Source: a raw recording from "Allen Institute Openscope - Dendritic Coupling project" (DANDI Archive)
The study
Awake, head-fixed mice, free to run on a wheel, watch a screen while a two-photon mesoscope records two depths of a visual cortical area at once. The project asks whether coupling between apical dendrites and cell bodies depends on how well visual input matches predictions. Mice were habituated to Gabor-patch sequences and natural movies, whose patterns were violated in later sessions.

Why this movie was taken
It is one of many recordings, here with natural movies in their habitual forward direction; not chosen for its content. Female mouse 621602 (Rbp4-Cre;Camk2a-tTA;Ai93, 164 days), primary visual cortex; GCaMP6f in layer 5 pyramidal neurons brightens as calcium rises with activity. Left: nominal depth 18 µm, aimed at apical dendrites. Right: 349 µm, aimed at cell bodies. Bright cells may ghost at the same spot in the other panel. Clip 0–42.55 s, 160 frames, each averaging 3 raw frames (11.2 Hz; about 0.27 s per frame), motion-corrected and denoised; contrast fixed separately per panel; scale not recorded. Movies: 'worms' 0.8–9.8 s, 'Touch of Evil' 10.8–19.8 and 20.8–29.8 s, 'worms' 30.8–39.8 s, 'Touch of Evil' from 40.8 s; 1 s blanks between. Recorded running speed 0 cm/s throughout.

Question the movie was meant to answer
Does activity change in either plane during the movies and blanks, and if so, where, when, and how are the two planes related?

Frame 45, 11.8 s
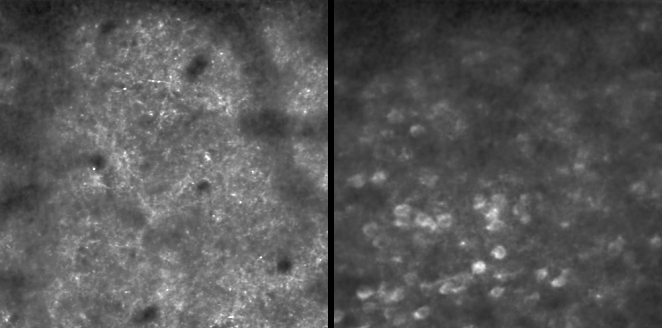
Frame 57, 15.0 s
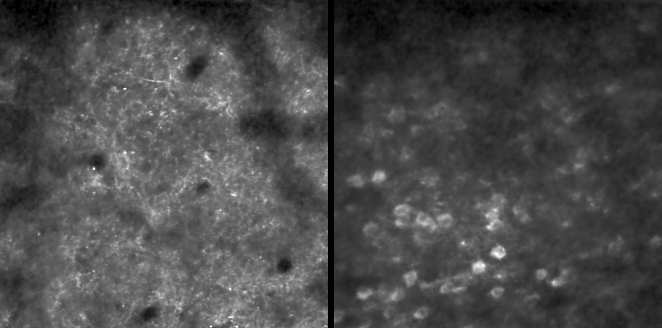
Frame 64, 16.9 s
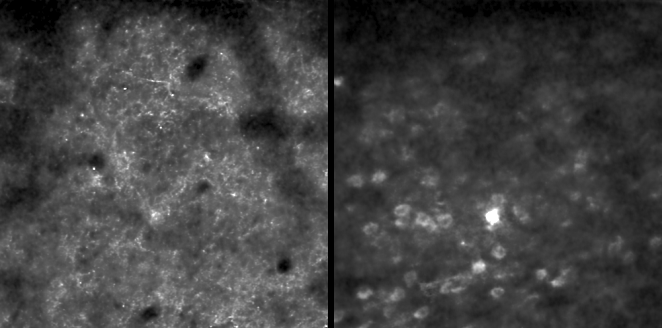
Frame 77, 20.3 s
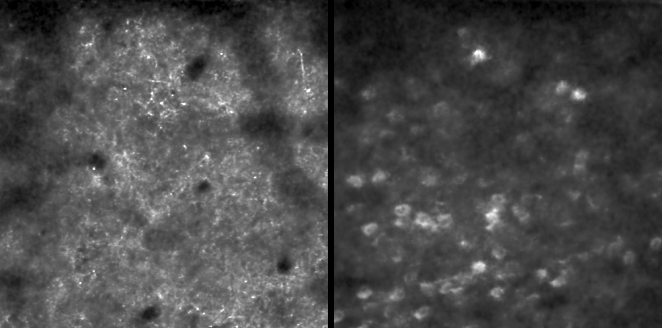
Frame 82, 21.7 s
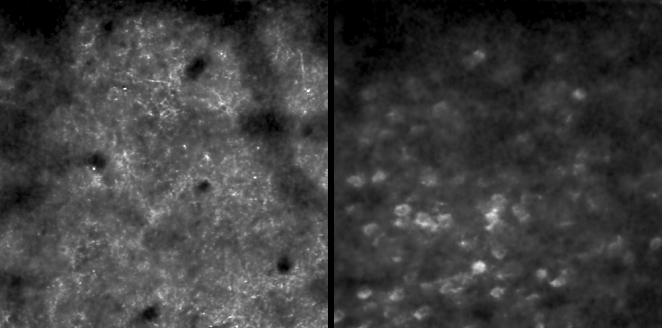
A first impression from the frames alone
A four-element sequence follows all three onsets at 10.8, 30.8 and 40.8 s and is not seen after the other two. Frames and notes show: the cluster soma fires first (11.0, 31.0, 41.2 s), then the ring-shaped cell (11.5, 31.3, 41.5 s). The compact spot is bright at 12.8-13.1 s, 31.3-32.6 s and 42.3-42.5 s. The soma below the central row is bright at 12.8-13.1 s and 31.6-32.6 s and lifts slightly at 42.5 s. The notes linked the last two elements only to the first and last of these onsets; the sheets add the 30.8 s presentation. None of the four stands out in the sheet frames at 1.3-3.5 s or 21.7-24.1 s. Inference: this may be a scene-locked ensemble response in film B of the stray-light order. Amplitudes vary strongly, so timing seems more reliable than size.

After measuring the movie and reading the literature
Two cells fire as some film clips start
In a mouse watching short films, one cell and then a second lit up just after three of five film starts; whether they answered the opening picture, the brightening screen, or were already primed cannot be separated with so few repeats.

The tests that would settle the cause, namely many repeats of each film, the screen signal and pupil size, cannot be run here. The clip holds five presentations, the last cut at 1.75 s.

The mouse sat still through 9 s films. The first reader saw four deep layer-5 elements fire in order after three of five film starts. Measured, this shrinks. The cluster soma rises by 330-452 units after all three starts and neither of the other two, and the ring soma follows it 3 of 3 times. The spot is later than the ring 2 of 3 times and tied once. The soma below has a clear transient once. The ring fires at four other times and the cluster soma at one. Of 96 deep regions, 3 lock to this triple of onsets, more than any time shift gives, and no other triple has any, across four thresholds. So the locking is real in this clip, for three elements.

Its cause is open. I favour ordinary responses to one film's opening, at about even odds. Background light rises after these three starts and falls after the other two, which fits one film but equally fits a response to brightening; the ring also rises at a separate brightening near 4.7 s, while cluster and spot barely do. Cluster and ring were also already raised before the three responding starts and not before the other two, so a carried-over active state is not excluded.

I had taken the population match as evidence of wrong film labels. It weakened on retest: once the first 2.5 s and the responsive cells are removed, presentations 2 and 4 no longer match in the deep plane, and 1 and 4, which share a label, match best. What remains is that 2 and 3 share a label yet match in neither light nor activity. In 527, dendritic regions lock to three onsets with three different labels, so onset locking cannot identify a film by itself.

In the same field two days later, cluster and ring lock to 0 of 5 onsets; film, day and violation session all differ, so the cause is unknown.

Averaging three frames and the authors' denoising limit timing: the cluster's 0.07-0.14 s half-rise is finer than a frame, so a start within the blank cannot be ruled out, and close orders could be altered. Clipping lowers the ring's largest peak. The excerpt removes most repeats. None of these makes cell-shaped transients of several hundred units.

Sparse movie episodes with stable timing and unstable gain are known in mouse V1 (PMC8397750), as are several movie-fields per cell (PMC10619982). I claim nothing new beyond this clip.

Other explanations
1. Brightening at onset, not scene content, about 22%. For: all three onsets brighten and the other two darken; the ring also rises (+121) at the brightening step near 4.7 s. Against: cluster (about +20, then a slow ramp) and spot (about +30) barely respond to that larger step. Confounded with film opening.
2. Carry-over state: cells already active fire at any next onset, about 15%. For: raised level before 3 of 3 responding onsets and 0 of 2 silent ones for cluster and ring. Against: pre-onset population patterns do not group the three onsets (r -.15, .12, -.07), and the spot's pre-onset level does not fit (43, -5, -15 against -20, 24). Not excluded.
3. Chance alignment, about 8%. For: five presentations, elements chosen after viewing, ring fires often. Against: survey null.
4. Internally generated sequence, about 3%. For: in 557 cluster then spot 1.9 s apart, once.
5. Imaging artefact, about 2%. Stray light is about 30 units against 240-565 for cluster and ring; in-plane shift at most 0.2 px; ghost weaker in the other panel. Axial motion was not measured directly. Running was 0 throughout.

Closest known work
Nearest: PMC8397750 (opened, passages). Mouse V1, 30 repeats of a Touch of Evil clip; sparse single-neuron episodes stable in time, unstable in gain. Same: timing firmer than amplitude. Differs: many repeats and weeks; here 3 elements, 3 onsets, layer 5.
PMC8397766 (opened, passages): V1 responses to this film drift across sessions; compatible with absence two days later, but not a test of it.
PMC10619982 (opened, passages): 97% of thalamo-cortical cells movie-tuned, more than 5 movie-fields per visual cell, intact when immobile; resembles the multi-peaked ring cell. Electrophysiology.
PMC10212951 (opened, passages): stimulus-specific response order to natural scenes in monkey V1/V4; differs in species, static images and faster timescale.
PMC10860604 (opened, passages), PMC10192216 (opened, no match): earlier soma/dendrite project. PMC6974354 (abstract only): soma-tuft coupling.
Left as new: nothing of biological kind; only this local description and the mismatch of presentations 2 and 3.

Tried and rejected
- Exchanged labels for presentations 3 and 4: proposed from checks, not upheld by a check.
- Film identity from background light: 527 has extra level steps and more shapes than films; light is weak on the other days.
- Onset locking as proof of film identity: in 527, 8 of 146 left-panel ROIs lock to onsets 2, 4, 5 although these carry three different labels (worms, flower, Touch of Evil), and 1 to 1, 2, 5. Either those labels are wrong or onset locking is not film-specific; ROIs may share a cell. After the first 2.5 s, 527 supports 1-3 (.095 deep, .088 left) but not 2-4 (-.039, -.005).
- One common label shift does not fit all movies. In 760 the pairs 1-4 (.151 deep) and 4-5 match with different labels.
- 557 as a label test: cluster and ring locked to no onset, but the spot peaks (+402) at 30.98 s after starting to rise before the 30.8 s onset, and cells are dimmer, so absence is uninformative about labels.
- Lag tests with presentation 5 have few usable lags.

